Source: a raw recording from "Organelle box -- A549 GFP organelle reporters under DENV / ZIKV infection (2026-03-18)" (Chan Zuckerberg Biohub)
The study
Live A549 human lung adenocarcinoma cells, each well carrying one GFP-tagged organelle marker, were imaged in 3D every 6 h on a spinning-disk confocal, with dengue virus, Zika virus or no virus (two uninfected wells).

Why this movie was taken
It is one field of dengue well C1, one of 9 for this marker, in a systematic collection comparing organelles across conditions; it was not chosen for an event. Left, grey: GFP-tagged MAP4, a microtubule marker, as a maximum projection that may not span the cells' whole depth, shown with gamma 0.7; the brightest parts can saturate. Right: label-free phase reconstructed from brightfield, one plane. Scale 0.353 µm per pixel. There are only 4 frames, at 0, 6, 12 and 18 h after the first; filming began a few hours after virus was added, exact delay and dose not given. No channel reports which cells are infected. Cells can move, divide or detach unseen between frames. Bleaching, drift and focus are uncorrected. Fields of one well may overlap and are not independent replicates.

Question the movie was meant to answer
Do the microtubule marker's distribution and the cells' shape, number and appearance change over 18 h in the dengue well, and does any change differ from the Zika and uninfected wells?

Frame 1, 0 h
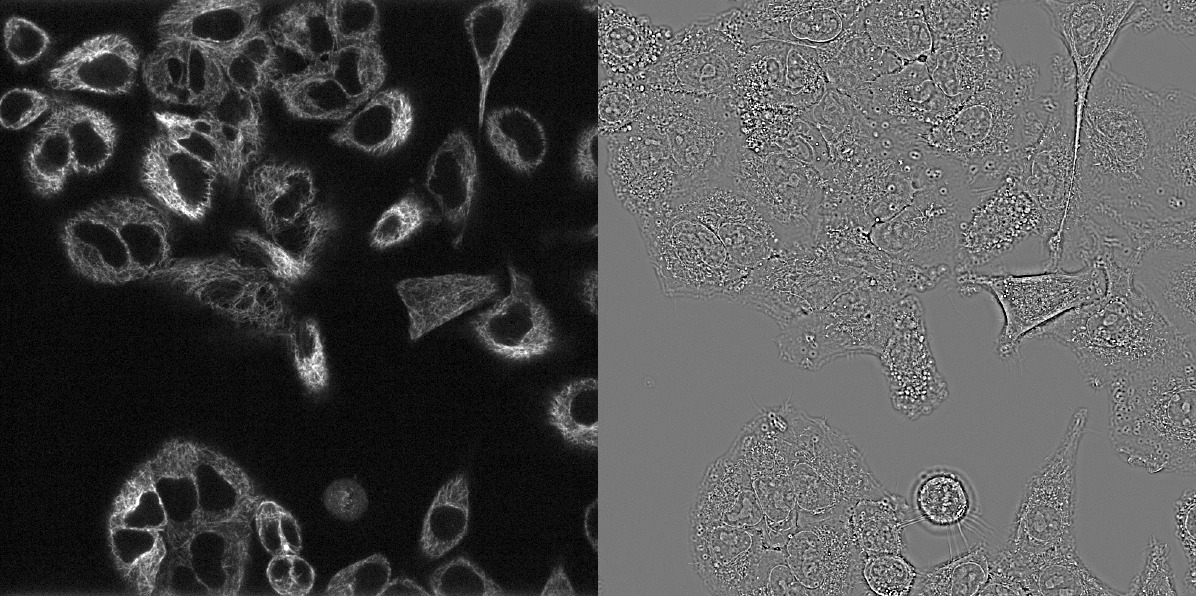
These A549 lung epithelial cells carry GFP on MAP4, a protein that binds along microtubules and stabilises them, so the signal reports the tracks on which motors carry organelles and on which the ER spreads. Dengue virus replicates on remodelled ER membranes near the nucleus, and in Zika-infected cells microtubules have been reported to gather into a cage around those sites [PMC8699624]. The experiment asks whether this network, or cell shape and survival, changes as infection proceeds.

A few hours after virus addition, most cells look like an attached, subconfluent epithelium. They sit in cohesive islands with cell-free gaps, and their microtubules form fine filamentous baskets around nuclei that exclude MAP4. Phase shows thin cell margins reaching well past the MAP4 signal, so the projection probably misses the flattest cytoplasm, and perinuclear crowding cannot yet be read as a viral effect. MAP4 brightness varies between neighbours, probably through differences in expression or bundling.

The culture is probably already dividing. One cell has rounded up, still tethered by retraction fibres, and holds faint, short MAP4 bundles near its centre within a diffuse haze, which fits a mitotic spindle better than detachment. Beside it, two small compact cells touch at an intense MAP4 spot, perhaps a midbody from a recent division. Another cell is drawn out into a long, microtubule-filled process. Many cells are granular in phase, some with beaded edges, but nothing here identifies which are infected. This is the baseline, not a pre-infection state.

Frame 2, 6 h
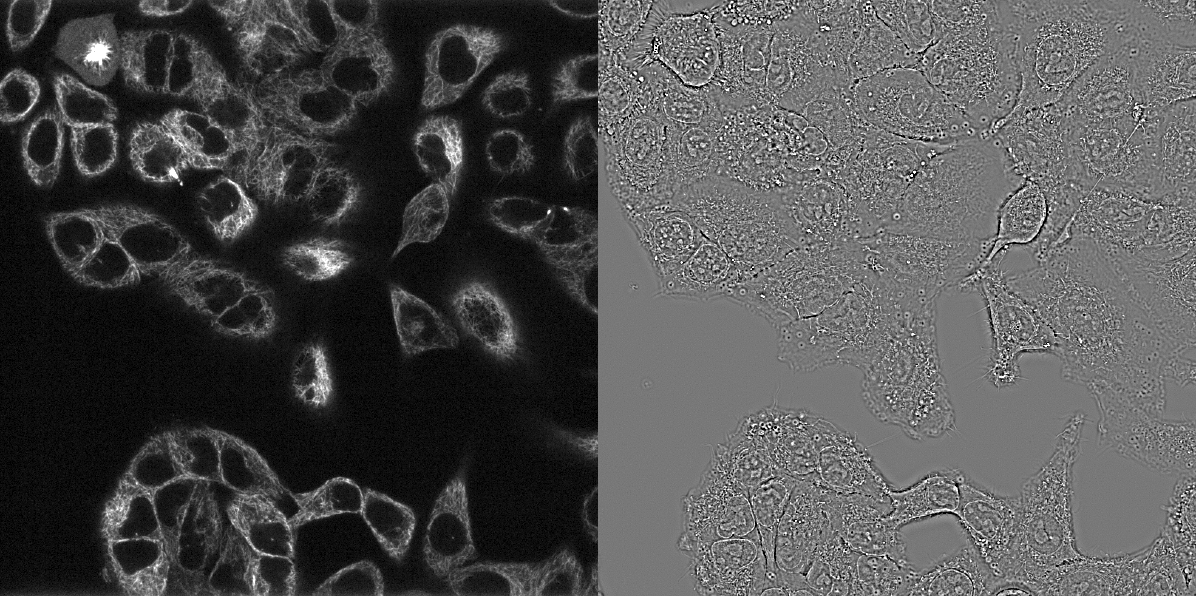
The culture is still dividing and spreading, with no sign yet of microtubule collapse. One upper-island cell has disassembled its interphase network and gathered MAP4 into an intense radial star within a diffuse cytoplasmic haze, as expected of a mitotic spindle; its exact stage is unclear. A short bright rod at one cell's edge and a close pair of bright spots about 6 µm apart between two neighbouring cells are probably bundled microtubules of midbodies, left by recent cytokinesis.

The earlier rounded cell is gone, and two attached cells now link the lower island to its neighbours there. They are probably its daughters, as expected if it was in mitosis, although migration is possible. The two compact cells beside it have probably flattened into the lower island, and the bright spot between them is lost, as after abscission. The long process is no longer extended, and cells have spread into much of the gap beside it; in phase, cells now cover about 81% of the field against 75% before.

Most interphase cells keep filamentous baskets. Their one-sided bundling was present at baseline, so it offers no clear evidence of a dengue-induced cage; infection may be early, sparse or simply compatible with division.

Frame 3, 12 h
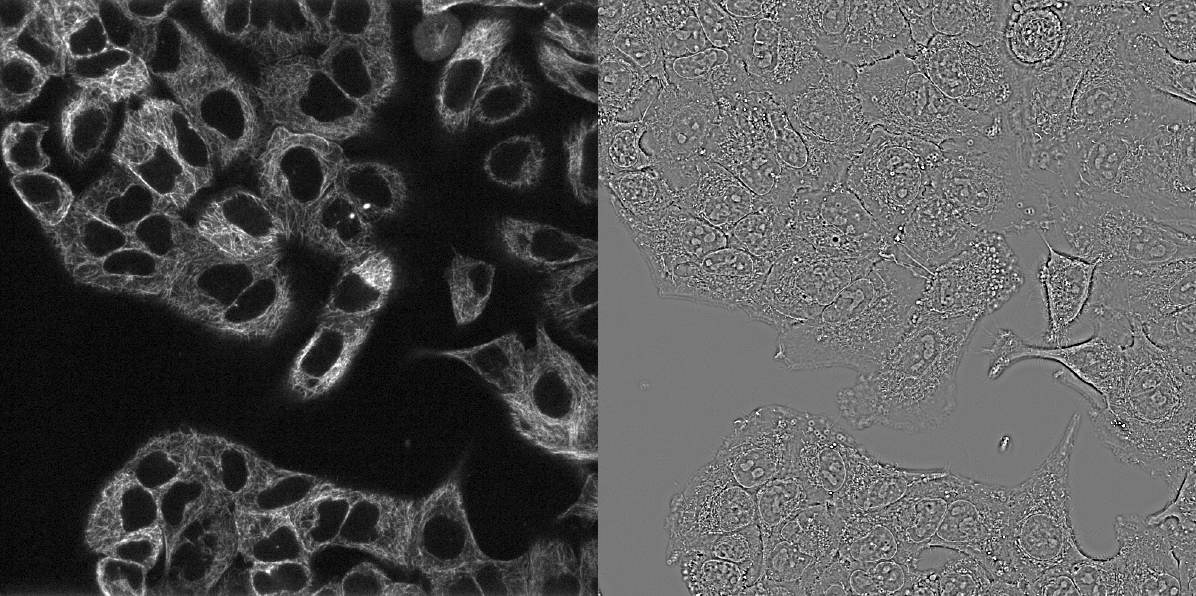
The epithelium keeps proliferating and rearranging, with interphase microtubule networks intact. The cell that held the MAP4 star is gone and attached cells with filamentous networks occupy its area, so it probably finished dividing, though its daughters cannot be traced. Two neighbours at the edge of the upper island now flank a close pair of bright spots, probably the microtubule bundles on either side of a midbody after a new division. The earlier pair of spots has disappeared. A round cell has appeared near the upper island, and its diffuse MAP4 haze contains a short central bundle, probably a mitotic spindle.

The upper island's hanging lobe has broadened into a thin lamella and now comes within a few micrometres of the lower island, with a fine thread between them. The cell-free cleft beside that lobe was already present; the cells lining it have shifted, and one extends a microtubule-containing tail into it. The lower island has become more continuous.

MAP4 baskets fill more of each cell and nuclear outlines look cleaner. The same filling appears in uninfected wells of this experiment by this time, so spreading, crowding or a change in sampled depth explains it better than dengue does. Dense one-sided MAP4 marks one cell in particular, a pattern present since baseline, so it remains weak evidence for a viral cage.

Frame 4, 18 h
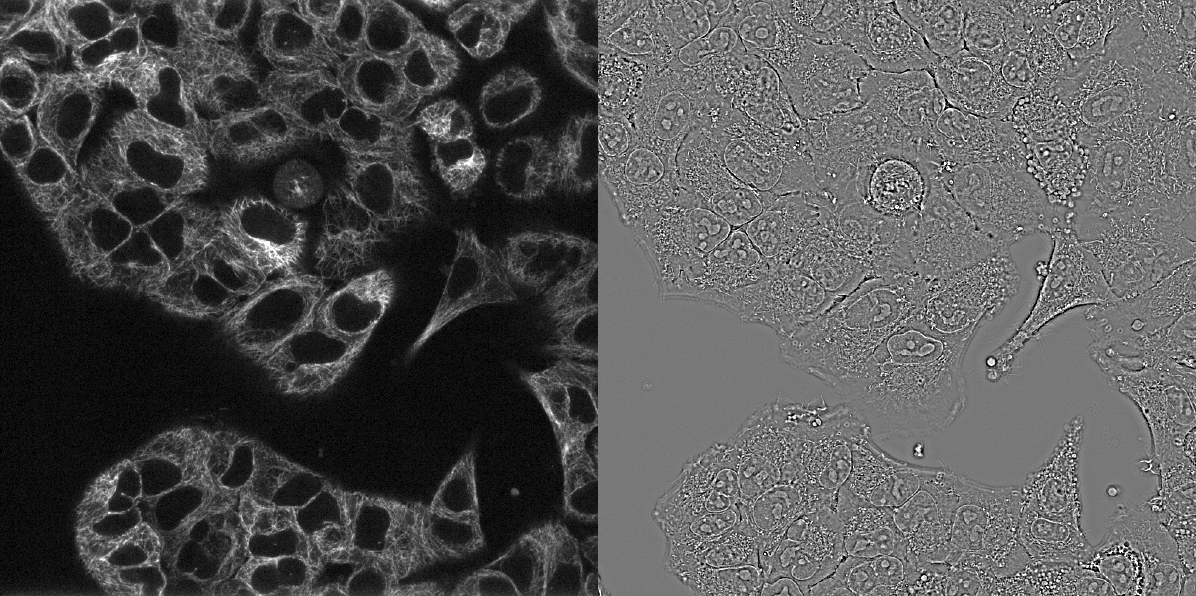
The epithelium is still dividing at the last time point. In the upper island, a large cell with a filamentous basket has probably given way to a round mitotic cell. Its MAP4 has left the interphase array for a short central spindle, surrounded by a haze of probably unbound protein. The midbody spots beside it are gone, consistent with abscission. The earlier round cell is also gone and attached cells occupy that area, favouring mitosis, though it cannot be traced.

The two islands have met: the lamella of the upper island's lobe now reaches the lower island, splitting the cell-free space in two. The two cells that hung from the upper island have merged into its margin. Across the remaining cleft, a spindly cell trails a microtubule-packed tail ending about where the earlier tail did, so an adhesion may have persisted while cells shifted.

Dense one-sided MAP4 persists in one upper-island cell. It also marks two compact, touching cells that share a beaded edge in phase. Their nuclei lie close together with MAP4 massed on the outer sides, as in daughters respreading after division, though stress or crowding is possible. Beaded cells occur in uninfected wells too, so this is not evidence of cytopathic change. Most neighbours keep intact networks, with no widespread microtubule collapse. That is not surprising so early: in a glioma line, mature dengue replication compartments appeared at 48 h, against 24 h for Zika [PMC8699624].

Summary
A549 cells use microtubules as tracks for organelles and, during mitosis, rebuild them into a spindle. GFP-MAP4 shows both states. At 0 h, a few hours after virus addition, attached islands held filamentous baskets around MAP4-free nuclei, beside one round, tethered cell with a faint spindle and a compact pair perhaps just divided. By 6 h that round cell was gone and two attached cells, probably its daughters, joined the lower island. Another cell had focused MAP4 into a mitotic star, and probable midbodies marked recent divisions. By 12 h attached cells with interphase arrays filled the star's area, a new pair of midbody-like spots had appeared, and another round cell held a short spindle. At 18 h a further cell was mitotic, and a lamella from the upper island had reached the lower one. Division and spreading therefore continued, and most interphase networks stayed intact. One-sided MAP4 bundling was present from the start. Two compact, beaded cells at 18 h look like respreading daughters, but infection is not reported.

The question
Partly answered. Between 0 and 18 h the islands become more crowded and make contact, and cells cover about 84% of the field in phase instead of 75%. Division probably contributes, though migration across the field edge prevents a strict count. Microtubules reorganise strongly only in apparently mitotic cells, seen in all four frames. Interphase baskets look fuller by 12 and 18 h: MAP4 fills about 69% of the cell area instead of 52%. This is not specific to dengue, because the same measure rises in three uninfected fields (from 37–44% to 54–67%), one Zika field (43 to 60%) and another dengue field (46 to 68%). Those fields also share the spindles, stars, beaded margins and one-sided MAP4, so no dengue effect stands out in this small comparison, which cannot exclude a subtle one. No field-wide collapse, clear viral cage or widespread cell loss appears. Dengue may simply be too early: in a glioma line its mature replication compartments appeared at 48 h [PMC8699624]. The movie cannot say which cells are infected.

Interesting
First, cells may keep certain attachment sites. The pointed tip of a cell at the lower island's right end stays within about 4 µm in all four frames, and a cell foot or tail tip beside the cleft lies within about 12 µm, although the cell bearing it changes shape and may not be the same one. Long-lived adhesions or sticky patches of substrate could pin them. Moderately sure for the first, less for the second; image paxillin with MAP4 every few minutes.

Second, the 6 h star sits off-centre in a cell that looks angular rather than fully round in phase. It could be a spindle viewed end-on, a monopolar spindle or a poorly rounded mitosis. A similar star in an incompletely rounded cell occurs in an uninfected well, so virus is not needed. Low confidence on stage; label DNA and centrosomes and inspect the 3D stack.

Third, a granular, beaded margin accompanies dense MAP4 in an upper-island cell at 12 h, yet a probable match has a smoother margin at 18 h, when a compact pair is beaded. Beading is also present at 0 h and in uninfected wells, so it is more likely a reversible state of poorly spread or respreading cells than death. Moderate confidence, since identity is uncertain; track faster with a death dye, then stain for dengue NS3 or double-stranded RNA.

